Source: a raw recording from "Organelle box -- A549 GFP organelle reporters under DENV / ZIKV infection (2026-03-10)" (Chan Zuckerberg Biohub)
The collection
Live A549 human lung adenocarcinoma cells, each well carrying one GFP-tagged organelle marker, were imaged in 3D every 6 hours on a spinning-disk confocal, in two uninfected wells, one Dengue-virus well and one Zika-virus well per marker. It allows organelles and cell shape to be compared with and without infection. Nobody chose this field for what it shows, so it may be uneventful.

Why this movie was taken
It is one of 31 uninfected control fields with this marker, from well B2; no virus was added. Left: GFP-tagged H2BC21, a histone H2B marking chromatin. Right: label-free phase, one plane of a volume reconstructed from brightfield, same field. There are only 4 frames, at 0, 6, 12 and 18 h after the first, so cells can move, divide or detach unseen between frames. Scale 0.353 µm per pixel (each panel about 210 µm wide). GFP is a maximum projection that may not span the cells' whole depth; it is shown with gamma 0.7 and fixed contrast, and the brightest parts can saturate. Bleaching, drift and focus were not corrected. Fields of one well may overlap and are not independent replicates.

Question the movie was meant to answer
Without virus, what do the number, position, shape and chromatin pattern of the nuclei, and the cells in phase, look like over 18 h, as a baseline for the infected wells?

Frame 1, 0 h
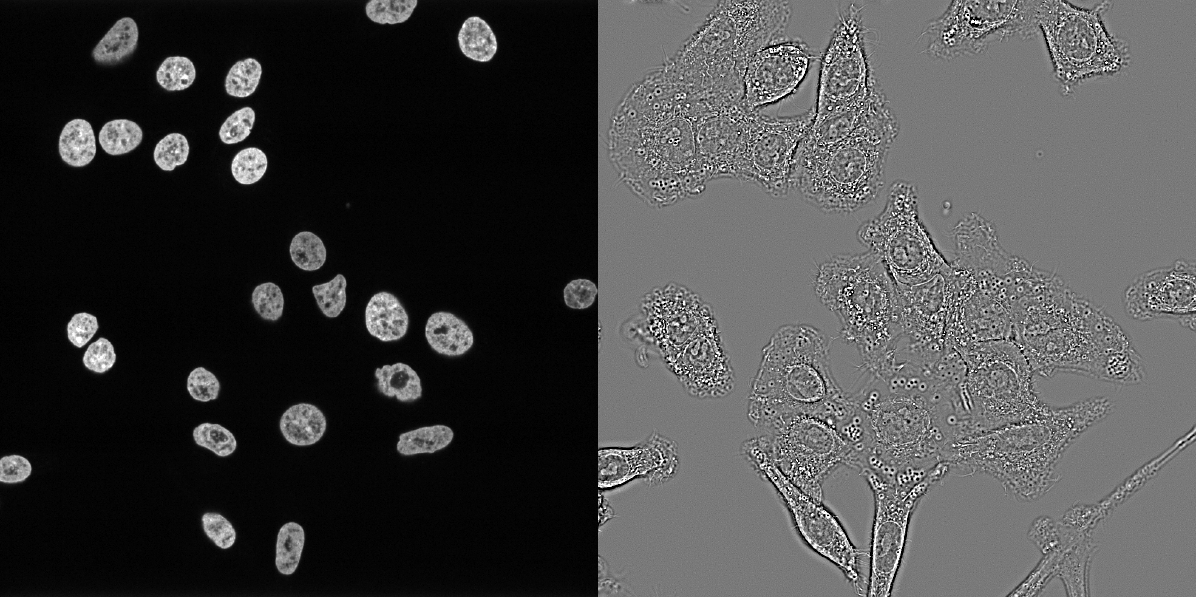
These are A549 cells, a lung adenocarcinoma line with epithelial character, that spread on the substrate, crawl, and multiply by division. GFP-tagged H2BC21 is built into nucleosomes, so its signal follows DNA packing: compact heterochromatin is bright, open euchromatin dimmer, and nucleoli, rich in RNA and protein, are left as dark holes. With no virus added, the series asks how much nuclei and cells change through growth, movement and culture conditions alone, the baseline for judging Dengue and Zika wells.

The population is subconfluent and in interphase: about 26 nuclei, some cut by the field edge, have mottled chromatin with dark nucleolar gaps, and none shows condensed mitotic chromosomes. Cells form loose islands with free space to spread into; most are flat with granular, vesicle-rich cytoplasm, while a few are elongated and bright-edged in phase. Two small, bright nuclei lie side by side within what looks like one cell body, probably recent daughters or a binucleate cell. Nuclear size varies, as expected from mixed cell-cycle stages and ploidy. One nucleus in the central island has a scalloped edge around a large dark hole, perhaps an enlarged nucleolus or a vacuole pressing in, so irregular nuclei occur here without added virus.

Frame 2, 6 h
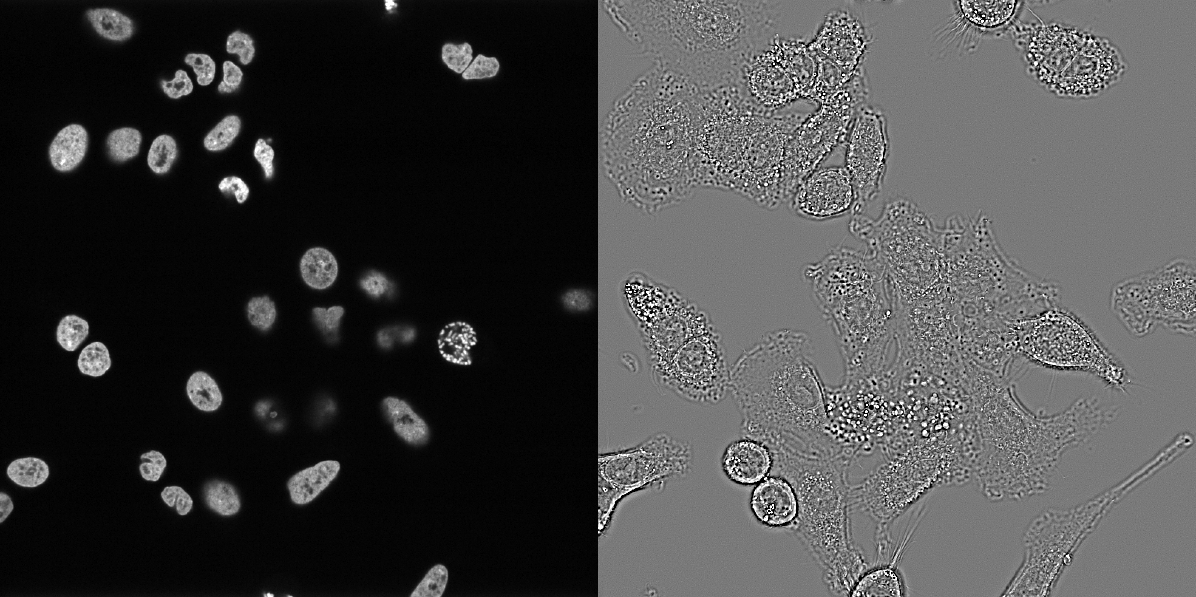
The population is cycling: cells have divided in several places, raising the count from about 26 nuclei to about 35, including those at the edges. In the upper island, a cluster of four small, indented nuclei and a brighter compact pair sit where fewer, larger nuclei were, probably sister sets in early G1, the compact pair the least decondensed. Below the central island, two rounded cells side by side carry small folded nuclei of about 105 µm²; their chromatin is already back to interphase brightness, so they are probably newborn G1 sisters past telophase that have yet to re-spread. The isolated cell at the upper right has also changed: its single oval nucleus has given way to two smaller abutting ones in one cell outline, so it has probably divided its chromatin, with cytokinesis uncertain. At the central island's margin, one nucleus has resolved into short bright rods within a round outline: late prophase, condensing while its cell retracts into a tapered shape. Two cells cut by the field edge are rounded with retraction fibres and intense chromatin, probably mitotic.

Several central nuclei look dim and blurred beside vesicle-rich cytoplasm; they probably lie outside the sampled depth, so this is not evidence of chromatin loss. The earlier side-by-side nuclei still share one apparent cell body, as a binucleate cell would, though sisters pressed together are not excluded.

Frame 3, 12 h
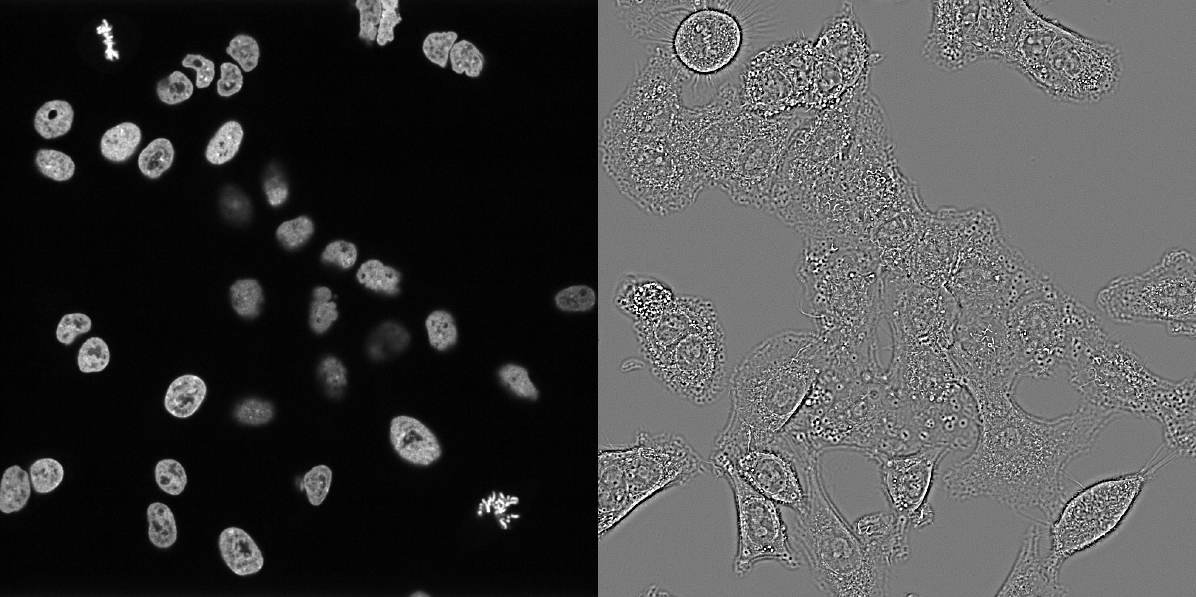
The population keeps cycling and spreading, with nuclei rising from about 35 to about 39 and two cells now in mitosis. In the upper island, a flat interphase cell has rounded up on retraction fibres, and its chromatin forms a narrow bar, a metaphase plate seen edge-on. Below the central island, a shortened, spindle-shaped cell holds separate chromosomes spread in a rosette, probably prometaphase before congression; its incomplete rounding suggests that rounding and chromosome condensation need not keep pace here.

The rounded sisters of 6 h have re-spread, and their folded nuclei have grown from about 105 to 140–165 µm² and become smoother with clear nucleoli, as expected for progress through G1. The prophase nucleus is gone; two interphase nuclei nearby are probably its daughters, though the division went unseen. Not every mitosis yields smooth nuclei: the rounded mitotic cell at the top edge has been replaced by two large, abutting, multilobed nuclei. Chromosome missegregation or envelopes forming around separate chromosome groups could produce these, but the division was not seen and the edge cuts them. Spreading cells have joined the upper and central islands.

One central nucleus is lobed with a tiny satellite body, perhaps a micronucleus, so uninfected nuclei can look abnormal. The side-by-side nuclei remain paired.

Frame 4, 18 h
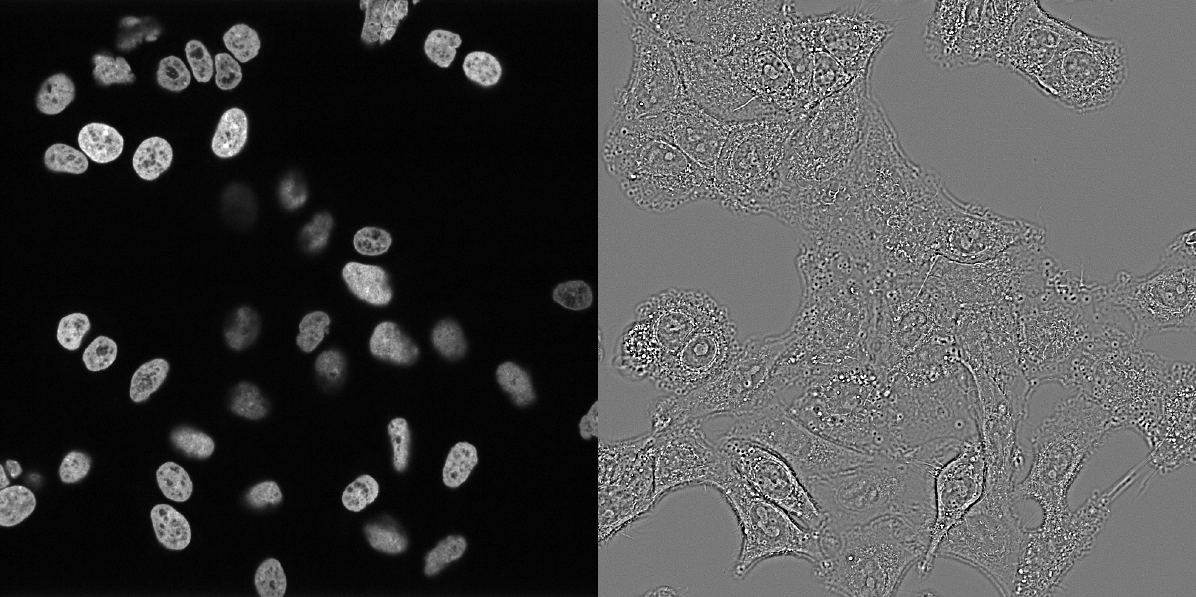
The culture ends the series still expanding: about 45 nuclei are visible, up from about 39 at 12 h and 26 at the start. Spreading cells have joined most islands into one sheet, and cells now cover about 70% of the field against 65% at 12 h and just over half at the start, so open ground remains. Migration into the field may add to division.

Both mitotic cells seen at 12 h have gone. The rounded metaphase cell has been replaced by flat cells with two irregular nuclei nearby, probably its daughters re-expanding their chromatin in G1. The chromosome rosette is gone as well, and two separate nuclei in spread cells near its site are plausible products, suggesting its incomplete rounding did not prevent exit from mitosis. Neither division was seen directly, and no condensed chromosomes are visible now.

Abnormal shapes persist. The two multilobed nuclei at the top edge remain divided into lobes, and the lobed central nucleus keeps its indentation with tiny bodies at its flank. The side-by-side nuclei still seem to share one cell body. At the left edge, a separate chromatin body about 6 µm across lies beside normal-sized nuclei, with a fainter one nearby; both are among flat, spread cells with no sign of shrinkage or blebbing, so micronuclei fit better than a dying cell. The uninfected baseline therefore includes growth, changing nuclear shape and occasional abnormal nuclei.

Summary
These A549 cells crawl, spread into free space and divide. H2B-GFP shows each cycle because chromosomes compact for segregation, then decondense inside re-formed nuclei. At 0 h, about 26 interphase nuclei sat in loose islands. By 6 h there were about 35: two upper-island nuclei had given way to four small, indented ones, a third probably to a brighter compact pair, and the upper-right nucleus to an abutting pair; two rounded neighbouring cells held small folded nuclei, already past telophase, and another nucleus had probably reached late prophase. At 12 h (about 39), one cell was in metaphase within a fully rounded body, and a spindle-shaped cell held scattered condensed chromosomes, while the 6 h rounded pair had re-spread with larger, smoother nuclei. A mitotic cell at the top edge had instead been followed by two multilobed nuclei, which stayed lobed at 18 h. By 18 h, no condensed mitotic chromosomes remained and the islands had largely merged, probably through division, spreading and some migration. The final count, about 45, is approximate because several nuclei are cut by the edges and small chromatin bodies lie at the left edge. Divisions are inferred from before-and-after states; none was clearly caught in anaphase.

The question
Partly answered. Uninfected nuclei increase roughly 1.7-fold within the field (all frames), although edge crossings prevent a true proliferation rate; two other uninfected fields checked by rough automated counts also rose, from about 27 to 40 and 17 to 31. Interphase chromatin stays mottled with nucleolar gaps, interrupted by condensation (6 and 12 h). Nuclei are oval to indented or lobed; many new daughters become larger and smoother between 6 and 18 h, but not all. In phase, cells go from separated islands covering just over half the field to a connected sheet covering about 70%, with transient mitotic rounding and no widespread detachment. Dim, blurred nuclei, especially from 6 h in the central sheet, limit chromatin measurements there; in-focus nuclei stay bright to the end, so this is not general chromatin loss. One field with six-hour gaps cannot establish well-to-well variation or rates of division and death.

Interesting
First, the four upper-island nuclei are small and indented at 6 h (about 110 µm²), mostly still indented at 12 h, and larger and rounder by 18 h (about 140 µm²), whereas the top-edge pair stays multilobed. Young G1 nuclei may take hours to regain shape, and some may never do so after a faulty mitosis; both could be mistaken for infection damage. Moderately sure of the first, less of the second; image every 5–10 minutes with a lamin and a cell-cycle reporter.

Second, two small nuclei share an apparent cell body throughout, their centres a steady 11–13 µm apart, which would suit a binucleate cell. The upper-right pair that appeared by 6 h instead moves apart, from about 11 to 16 µm between 12 and 18 h, as attached sisters might. Pairing is clear, the cause is not; membrane and midbody labels would separate them.

Third, vesicle-rich central cells carry vacuole-like bodies about 2 µm across, present from 0 h, crowded at 6 h (about twice as many counted as in the other frames, though focus affects this) and sparser afterwards, without virus. Other work reports extensive ER-derived vacuoles in Zika-infected cells [PMC6971992], so vacuoles alone may not indicate infection here. The bodies are clear, their identity is not; they could be lipid droplets, lysosomes or macropinosomes. Lipid dye, LysoTracker and dextran uptake would distinguish them, with viral-antigen staining in infected wells.

